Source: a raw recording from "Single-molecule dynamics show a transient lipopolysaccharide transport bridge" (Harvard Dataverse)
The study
The authors label one subunit at a time of the LPS transport machine (LptA, B, C, D or E), which carries LPS from the inner to the outer membrane, and film single molecules in bacteria (inferred to be live Escherichia coli). Other sets alter LptC or inhibit LpxC.

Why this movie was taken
One of many recordings of the separate subunits at 0.1 s per frame, made for tracking; not chosen for its content. Cells are untreated; no stimulus is recorded. Yellow to white: fluorescent LptD, the outer-membrane barrel (tag and dye unknown), by TIRF, which lights only the cell side next to the coverslip. Blue: cell bodies from one inverted phase-contrast still taken about 41 s earlier and repeated in every frame, so it cannot show change and may be offset. 150 frames, 0.10 s apart, 0 to 14.9 s, the start of a 60 s recording. Spot-rich 30.7 µm crop, 0.080 µm per pixel, lightly smoothed, static background subtracted, fixed contrast (brightest objects saturate), no bleach or drift correction. Spots are diffraction-limited; they may vanish by bleaching, blinking or leaving the lit zone, and some may be dye on the glass.

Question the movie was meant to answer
Where do LptD spots lie relative to the cells, do they move or stay in place, and how long does each remain visible?

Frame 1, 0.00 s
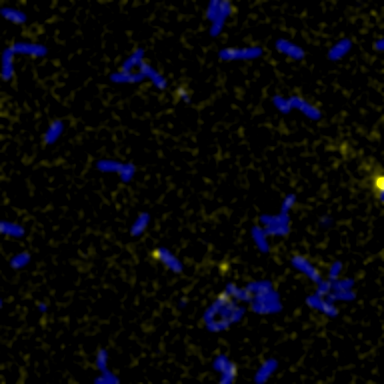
These rod-shaped bacteria, probably *E. coli*, build an outer membrane whose outer leaflet is largely LPS. From other work, LptB, F and G use ATP to extract LPS from the inner membrane, and LptC and a periplasmic LptA bridge pass it to LptD. LptD, a β-barrel plugged by LptE, inserts it into the outer leaflet. Outer-membrane barrels generally diffuse very little, and docking to the bridge would tether LptD further, so this recording asks whether single LptD molecules stay put or wander, and for how long they can be followed.

At the start, the cells lie as singles, pairs and small clusters, and most show no distinct LptD spot. That probably reflects sparse labelling, prior bleaching or molecules outside the TIRF zone rather than absence of LptD, which is essential in *E. coli*. One clear candidate sits at the pole of an isolated cell, and a weaker one at the margin of the ring-shaped cluster. Another spot lies in open space above that cluster, so it may be dye on the glass or a cell that arrived after the earlier phase still. The saturating spot at the field's edge is far brighter than the others and is probably an aggregate or several dyes. One frame cannot show mobility.

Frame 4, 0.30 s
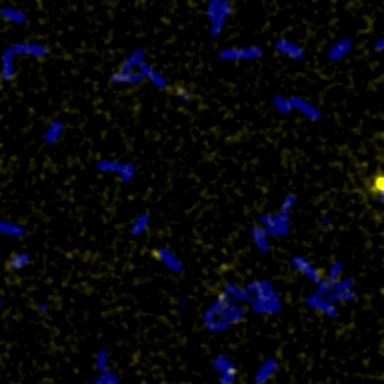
The LptD candidates stay put over these 0.3 s, as expected for a barrel held in a crowded outer membrane. The spot at the isolated cell's pole and the one on the ring-shaped cluster's margin keep their places to within roughly their own blur. Two fainter candidates also recur in place, one on the paired cells at the lower edge of the field and one beside a small fragment near the triangular cluster. An inner-membrane protein diffusing freely at about 0.1 µm²/s would typically shift some 0.3 µm in this time, so fast wandering looks unlikely, though slow diffusion would not yet show.

Stillness alone does not prove tethering to the LPS bridge: the off-cell spot is just as fixed, and stuck dye would behave the same way. That spot and the polar one end dimmer than they began, but both flicker between frames, so neither can be called bleached.

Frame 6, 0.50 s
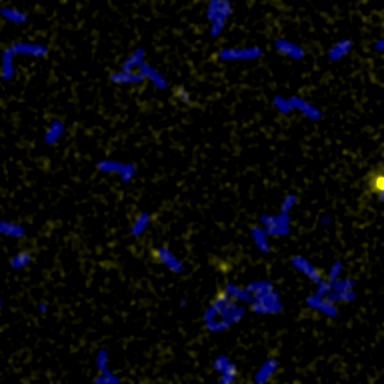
The LptD candidates still hold their places, so half a second of imaging has shown no wandering. The spots at the isolated cell's pole and on the ring-shaped cluster's margin remain where they were. Free diffusion at 0.1 µm²/s would by now typically carry a molecule about 0.45 µm, so the case against fast motion is a little stronger. Slow movement within the outer membrane, or tethering to the LPS bridge, would look the same this early.

The off-cell spot brightens again in the same place, so its earlier dimming was flicker, not bleaching. The spots on the lower paired cells and beside the small fragment are fainter now, but that is within the same flicker.

The polar spot is centred a few tenths of a micrometre outside the cell outline. An outer-membrane protein should lie at the rim, but the earlier phase still may be offset, and dye on the glass beside the cell remains possible.

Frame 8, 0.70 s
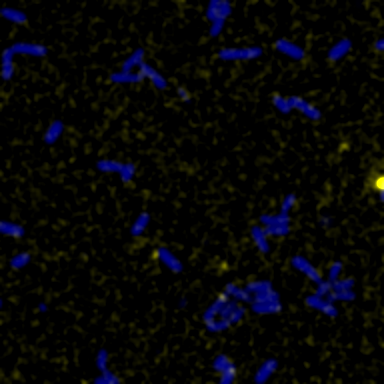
The LptD candidates on cells remain fixed, so 0.7 s of imaging still shows no wandering. The spots at the isolated cell's pole and on the lower paired cells keep their places. The latter brightens at 0.60 s, confirming that its earlier fading was flicker. Beside the small fragment, the light at 0.60 s is centred about 0.4 µm farther along the fragment than before, and the original site dims to about half by 0.70 s. A second emitter on the fragment is likelier than one barrel hopping that far, so this candidate may not be a single LptD.

The molecule on the ring-shaped cluster's margin is dimmer in both new frames but still visible in place. A single dye usually bleaches in one abrupt step, so this partial loss looks more like blinking, a weak photon count or a change in dye orientation or depth. A few more frames are needed to tell.

In open space between a cell pair and the saturating spot, a spot at a site that also glowed weakly in the first frames returns abruptly at 0.70 s. With no mapped cell there, it is probably dye stuck to the glass and blinking, and says little about LptD.

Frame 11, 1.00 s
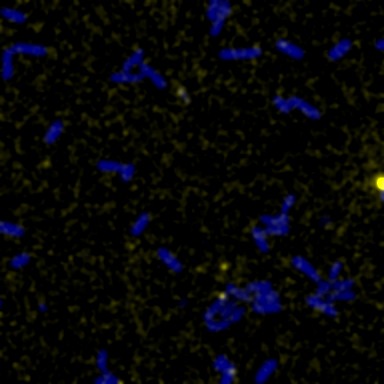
The surviving LptD candidates still show no wandering, now over a full second, in which free diffusion at 0.1 µm²/s would typically carry a molecule about 0.6 µm. The molecule on the ring-shaped cluster's margin is bright again in the same place, so its dimming was flicker, not bleaching. Beside the small fragment, the original site lights up again at 0.90 and 1.00 s. One anchored molecule blinking could do this, but since the light briefly came from farther along the fragment, two fixed emitters with independent flicker fit better. The spot on the lower paired cells persists.

The polar candidate fades at 0.80 s and is barely above background by 1.00 s. No spot moves away from the pole, so blinking or bleaching is likelier than diffusion along the membrane, but its absence is too brief to choose between them.

The open-space spot persists at 0.80 s, weakens and is lost by 1.00 s. Its return to a site lit at the start makes noise unlikely and favours stuck, blinking dye.

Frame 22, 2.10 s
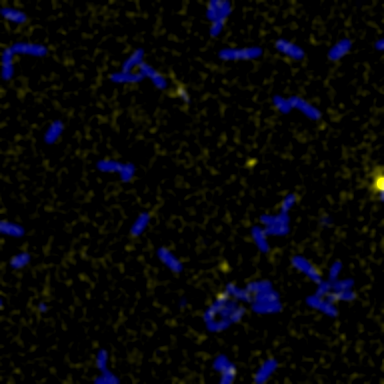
The LptD candidates still visible remain anchored after 2.1 s, and even slow wandering is becoming hard to fit. The spots on the ring-shaped cluster's margin, on the lower paired cells and beside the small fragment dim at times but keep returning to within about 0.1 µm of the same place. A fourth, about half as bright, also holds still on the flank of a cell in the star-shaped cluster. Free diffusion at 0.1 µm²/s would typically have carried a molecule about 0.9 µm, and even 0.01 µm²/s about 0.3 µm. Crowding among outer-membrane proteins could hold a barrel this still without any LPS bridge, and the off-cell spot is just as fixed, so stuck dye remains an alternative.

The polar candidate leaves at most a faint trace until about 1.4 s and does not return. Over a second without a clear spot makes bleaching likelier, although a long dark state is possible.

A compact spot appears abruptly at 2.10 s in open space, away from any mapped cell. It is probably dye landing on the glass or leaving a dark state, so it should not count as LptD.

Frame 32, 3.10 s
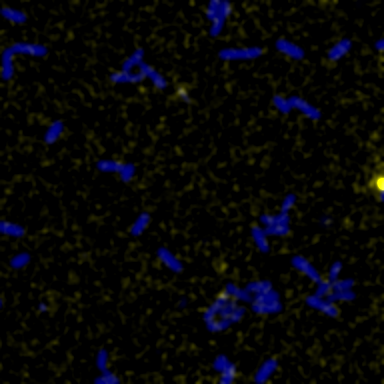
The three brighter LptD candidates stay anchored through 3.1 s, which fits a barrel confined in the outer membrane, whether by crowded neighbours, the LPS bridge or both. The molecules on the ring-shaped cluster's margin and beside the small fragment are still in place at 3.10 s. The one on the lower paired cells dips slightly around then but stays well above background, within its flicker. Free diffusion at 0.01 µm²/s would by now typically give about 0.35 µm of displacement, and none is evident. The weaker candidate on the star-shaped cluster is lost abruptly after 2.20 s without shifting, as when one dye bleaches or goes dark. The polar candidate remains absent, so bleaching gains a little more support.

The open-space spot that appeared at 2.10 s stays put and is gone by 2.70 s. Dye detaching from the glass, bleaching or blinking could each end it. The older off-cell spot dips around 2.60 s and recovers by 2.70 s in the same place. Since it has lasted as long as the cell-associated candidates, neither long visibility nor stillness alone identifies LptD.

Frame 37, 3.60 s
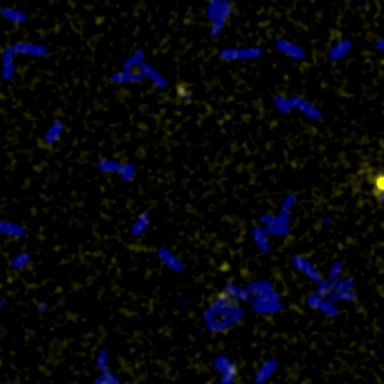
The LptD candidates show no new behaviour: all three keep their places, so the anchored reading now rests on 3.6 s. The molecule on the lower paired cells brightens again at 3.30 s where it was, so its weakening at 3.10 s was flicker, not bleaching. The candidate beside the small fragment dips at 3.40 s and is back in place by 3.50 s, as expected for a fixed emitter with a fluctuating signal. The one on the ring-shaped cluster's margin stays at its usual level.

This stillness has a limit. At 0.001 µm²/s a freely diffusing barrel would typically have moved only about 0.12 µm, close to what can be judged here, so very slow creep within the outer membrane remains possible. The polar candidate is still absent, and the off-cell spot still holds its place, so stuck dye cannot be excluded for the others.

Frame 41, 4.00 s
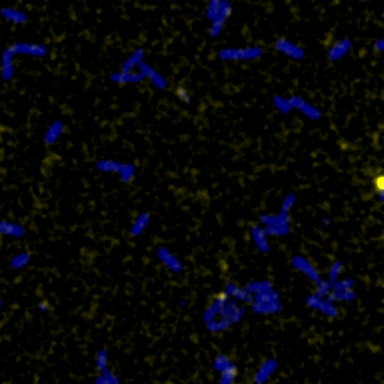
The three LptD candidates remain anchored at 4.0 s, consistent with a barrel confined in the outer membrane, though the movie does not show what confines it. The molecule on the ring-shaped cluster's margin stays visible, while those on the lower paired cells and beside the small fragment fluctuate without a clear shift. Their positions still cannot separate crowding from docking to the LPS bridge.

Away from the cells, a compact spot appears abruptly at 3.90 s between a cell pair and the saturating spot, then weakens in place by 4.00 s. It lies within about 0.1 µm of the spot seen there at the start and at 0.70–0.90 s, so one stuck dye leaving a long dark state is likelier than a new arrival, and "vanished" would not always mean bleached. That caution extends to the polar candidate, which still shows no clear return. The older off-cell spot dips at 3.80 s and recovers at 3.90 s.

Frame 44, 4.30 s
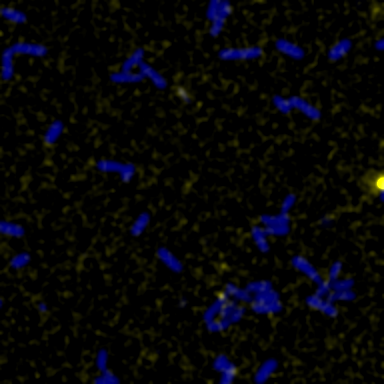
The three LptD candidates show no new behaviour by 4.3 s, still consistent with barrels held in a crowded outer membrane, docked to the LPS bridge, or both. The molecules on the ring-shaped cluster's margin, beside the small fragment and on the lower paired cells all stay in place within their usual flicker. The polar candidate shows no clear return.

The open-space spot seen at 3.90 s is nearly gone by 4.10 s, so it lasted only about 0.2–0.3 s, much like its earlier bright stretch at that site. Just then another spot switches on abruptly near the field's far corner, in open space and about as bright as the cell-associated candidates. With no mapped cell there, it is probably dye landing on the glass or leaving a dark state. Brief visits suit dye better than a stable membrane barrel, but duration cannot sort the rest: the older off-cell spot persists as long as the cell-associated candidates, so a long-lived, fixed spot need not be LptD in a cell.

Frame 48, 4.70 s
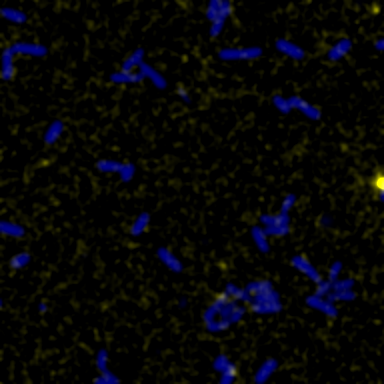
The three LptD candidates remain anchored through 4.7 s, and their signals rise and fall largely independently. The molecule on the ring-shaped cluster's margin brightens at 4.40–4.50 s and dims by 4.60–4.70 s, while the nearby off-cell spot peaks at 4.60 s. The one beside the small fragment drops abruptly at 4.60 s to little more than half its former level, while the one on the lower paired cells stays visible. A shift in focus or illumination should affect neighbours together, so photon noise, each dye's own blinking or reorientation, or loss of one of several emitters on the fragment is likelier. It has recovered from a dip before, so two dim frames do not yet show bleaching.

The open-space spot near the field's far corner stays on in place, as bright as the cell-associated candidates. With no mapped cell there, it is probably dye on the glass. A faint brightening on one short cell at 4.70 s is seen in a single frame, too little to call a newly visible LptD.

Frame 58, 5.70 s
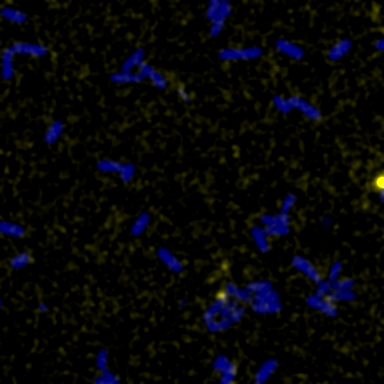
The LptD candidates remain anchored through 5.7 s, still fitting barrels confined in the outer membrane by crowding, the LPS bridge or both, but two of them have changed level. The molecule on the ring-shaped cluster's margin now averages about 1.4 times its level before 4.4 s, without moving. Several things could do this: a second labelled molecule at the same spot, dye reorientation or a small change in depth. The signal beside the small fragment has instead stayed at little more than half since 4.60 s, and what remains is centred about 0.2 µm from its former place. A lasting partial loss with such a shift points to one of several emitters going dark, so this is poor evidence about a single LptD.

The molecule on the lower paired cells and the off-cell spot keep their usual levels, so the opposite trends are not a shared change in focus or illumination, although a small shared flicker may exist around 5.00–5.40 s.

The brightening on one short cell at 4.70 s does not persist, so it was probably noise or a very brief emission. The spot near the field's far corner stays on continuously, as expected for dye stuck to the glass.

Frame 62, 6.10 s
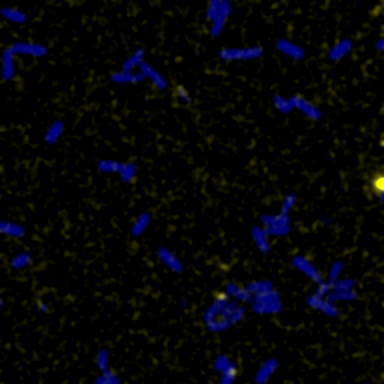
The LptD candidates remain anchored through 6.1 s, still as expected for barrels confined in the outer membrane, although docking to the LPS bridge cannot be told from crowding. The molecule on the lower paired cells is clear from 5.80 s, at the same site on the cell margin, and the one on the ring-shaped cluster's margin keeps its raised level. The signal beside the small fragment dips to about half of its already reduced level from 5.80 to 6.00 s. A shared focus or illumination change should not push neighbours in opposite directions, so photon noise or each dye's own blinking or reorientation again explains most of the flicker.

The fragment's signal recovers at 6.10 s. Reappearance after roughly 0.3 s suggests a fixed emitter blinking or dipping into noise, so counting each bright stretch separately would underestimate how long it lasts; but more than one emitter probably shares the fragment, which blurs that count. The off-cell spot still holds its place, so stuck dye remains an alternative.

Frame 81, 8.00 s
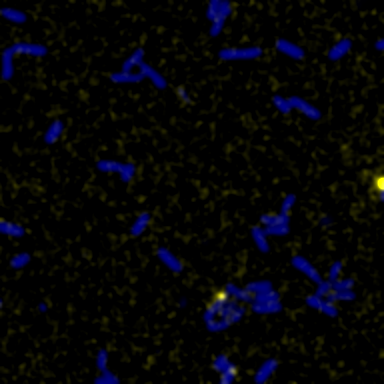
The LptD candidate on the ring-shaped cluster's margin becomes much brighter while staying anchored. It climbs in stages after 6.1 s and from 6.9 s holds more than twice its level of the first four seconds, with no lasting shift. The one on the lower paired cells rises at most slightly and the off-cell spot not at all before it vanishes, so illumination or focus cannot explain most of this. More labelled LptD emitting at one site, dye reorientation, or membrane moving closer to the glass could. In other work LptD forms clusters in the outer membrane (PMC11912417), so several at one place would not be surprising.

Eight seconds is also long enough to count against slow creep: free diffusion at 0.001 µm²/s would typically give about 0.18 µm, and the position scatters by only about 0.05 µm. Crowding, the LPS bridge or both could hold it.

The older off-cell spot keeps its level until 7.10 s and is lost between 7.20 and 7.30 s, a single step typical of one dye bleaching or detaching. The far-corner spot goes equally abruptly by 7.70 s after 3.6 s. Beside the small fragment the compact spot gives way, from about 6.9 s, to a weak glow spread along the fragment, more like stained or autofluorescent debris than one LptD.

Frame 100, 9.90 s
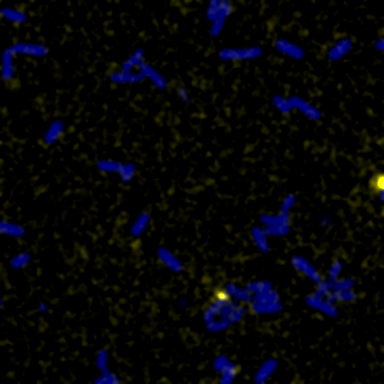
The LptD candidate on the ring-shaped cluster's margin remains anchored at 9.9 s, as expected for a barrel held by crowded outer-membrane neighbours, the LPS bridge or both. It stays bright in every frame, at more than twice its starting level, and shifts by less than 0.1 µm; free diffusion at 0.001 µm²/s would typically give about 0.2 µm since the start. Such a raised, steady level suggests several dyes rather than one, though reorientation or depth could also raise it. It sits at the end of one cell where that nearly meets a neighbour, so its host cell is uncertain.

The candidate on the lower paired cells falls abruptly after 8.20 s to about a third of its level, stays low for some 0.6 s, and then returns at the same site from 8.90 s, mostly weaker than before. The margin molecule does not dip with it, so blinking or reorientation of its own dye is likelier than a focus change, and the loss was not bleaching. The weak glow along the small fragment persists, with a brief rise around 9.50–9.70 s.

The older off-cell spot shows no clear return, which makes bleaching or detachment likelier than a short dark state.

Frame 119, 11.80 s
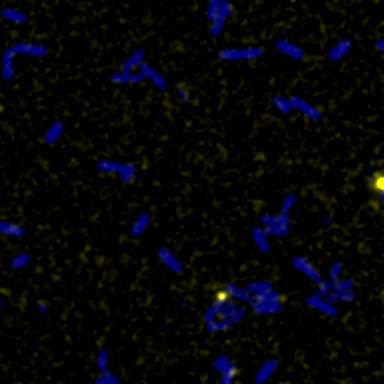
The LptD candidate on the ring-shaped cluster's margin stays anchored through 11.8 s, still fitting a barrel confined by outer-membrane crowding, docking to the LPS bridge or both. It is visible in every frame, moves by less than about 0.1 µm and keeps its raised level with no abrupt, lasting loss of signal, so how many dyes it holds remains unproven.

The candidate on the lower paired cells is visible for most of this interval at the same site, fluctuating, and by 11.3–11.8 s is back near the level it had before 8.2 s. Its long dim spell was therefore not bleaching. The margin molecule holds steady meanwhile, so a shared focus or illumination change explains this poorly, and photon noise or the dye's own blinking or reorientation is likelier. The signal along the small fragment continues only as a weak, extended glow.

The polar candidate and the older off-cell spot show no clear, sustained return.

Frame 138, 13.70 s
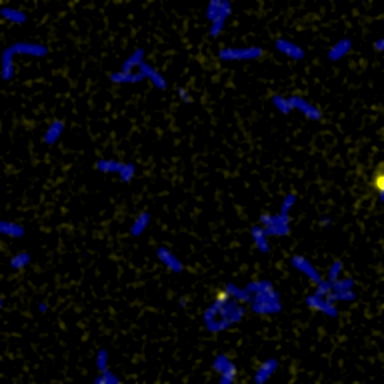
The LptD candidate on the ring-shaped cluster's margin stays anchored through 13.7 s while its emission drops by about a third. That still fits a barrel confined by outer-membrane crowding, the LPS bridge or both; free diffusion at 0.001 µm²/s would typically give about 0.23 µm by now, and its shift remains within roughly 0.1 µm. The molecule is bright until 12.20 s, falls abruptly by 12.30 s and then fluctuates around the lower level, weakest at 13.40–13.50 s and stronger again at 13.60–13.70 s, always in the same place. The step is nearly as large as the whole signal of the off-cell spot that vanished in one step near 7.2 s. It therefore looks like one of several dyes bleaching or going dark, with others still emitting, although reorientation or a change in depth could also reduce the light. A focus change is unlikely, because the candidate on the lower paired cells keeps its level across the drop.

That candidate stays visible at its old site throughout. The weak glow along the small fragment is barely above noise in single frames, so whether any LptD persists there is uncertain.

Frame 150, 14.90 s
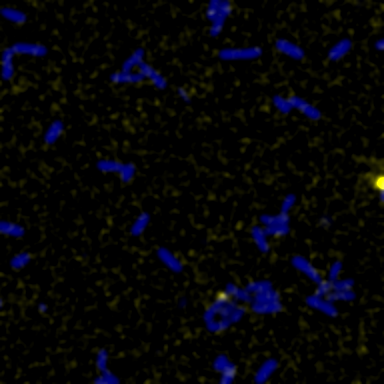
The LptD candidate on the ring-shaped cluster's margin remains anchored at 14.9 s, still fitting a barrel confined by outer-membrane crowding, the LPS bridge or both. Its average position at the end lies within about 0.05 µm of that in the first second, whereas free diffusion at 0.001 µm²/s would typically give about 0.24 µm. It brightens around 14.20–14.50 s and dims again, but on average keeps the lower level it fell to at 12.30 s. The loss is therefore lasting within this recording, as expected if one of several dyes bleached, with blinking, reorientation or noise on top. What remains is still brighter than at the start. Its visible lifetime is at least 14.9 s, since this segment ends before the signal does.

The candidate on the lower paired cells stays visible at its old site, weakening slightly at the end; the glow along the small fragment stays near noise. The polar candidate, lost by 1.00 s, shows no clear return. These durations mix dye behaviour with any LptD release, so they are not residence times at the bridge, and the similarly fixed off-cell spot keeps stuck dye possible.

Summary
From other work, LptB, F and G use ATP to extract LPS, which crosses the LptC–LptA bridge to LptD (PMC8727689). LptD, a barrel plugged by LptE, inserts it into the outer leaflet. The movie shows LptD labels, not LPS flow. Most cells show no distinct spot, probably because labelling or detection is sparse. A candidate at an isolated cell's pole fades from 0.80 s, is lost by 1.00 s and shows no clear return. A weak one on the star-shaped cluster is lost after 2.2 s. The candidate on the ring-shaped cluster's margin is steady for 4 s, more than doubles in stages by 6.9 s, falls by about a third in one step at 12.3 s and is still present at 14.9 s, always within about 0.1 µm. Another on the lower paired cells is visible almost throughout at one site, apart from a deep dip at 8.3–8.8 s. The signal on a small fragment halves at 4.6 s and leaves a weak glow along the fragment. The stillness on cells fits barrels confined by crowded outer-membrane neighbours, the LPS bridge or both. However, an off-cell spot was equally fixed until it vanished in one step at about 7.2 s.

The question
The movie answers partly. Position: the few candidates lie at a cell pole, on cell margins or on a fragment (0.00, 1.00, 4.30 s), which suits an outer-membrane protein, but the earlier phase still may be offset and some spots lie off cells. Movement: none is evident on cells. The margin candidate keeps its place at 0.00, 4.30, 8.00 and 14.90 s, making free diffusion at 0.001 µm²/s very unlikely and even 0.0005 µm²/s unlikely, though one track, possibly of several molecules, is weak evidence. It fits reports that outer-membrane proteins are immobile (PMC11912417). Duration: the polar candidate is visible for about 1 s, the star-cluster one for about 2.2 s, and the margin and paired-cell candidates to the end of the 14.9 s. Blinking, bleaching and stuck dye prevent reading these as LptD residence times.

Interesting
1. The longest-lived candidate, at the end of one cell close to a neighbour, more than doubles between 4.4 and 6.9 s and loses about a third in one step at 12.3 s, while the paired-cell candidate changes little. Several labelled LptD molecules in one patch, blinking on and then bleaching, is a good guess, since LptD forms clusters in other work (PMC11912417); a change in depth or orientation, or a vesicle between the cells, could also contribute. I am confident of the changes but not of their cause. Intensity-step analysis of the full 60 s and a membrane dye would help.

2. One signal follows a fragment much smaller than a cell: its brightest point shifts along the fragment at 0.60 s, and after about 7 s only an extended glow remains. It might be several LptD molecules in outer-membrane debris or vesicles, autofluorescence, or dye bound to debris. Confidence that it is not one fixed LptD is fairly high. Membrane staining and an unlabelled-strain control would test it.

3. The polar candidate, if real, could reflect LptD kept in old-pole material; in other work, *E. coli* inserts few new outer-membrane barrels at old poles (PMC9242858), although LptD clusters were scattered over the surface (PMC11912417). One spot, centred slightly outside the outline, makes this a guess. Simultaneous phase imaging, many cells and pole-age tracking by pulse-chase labelling would test for enrichment.

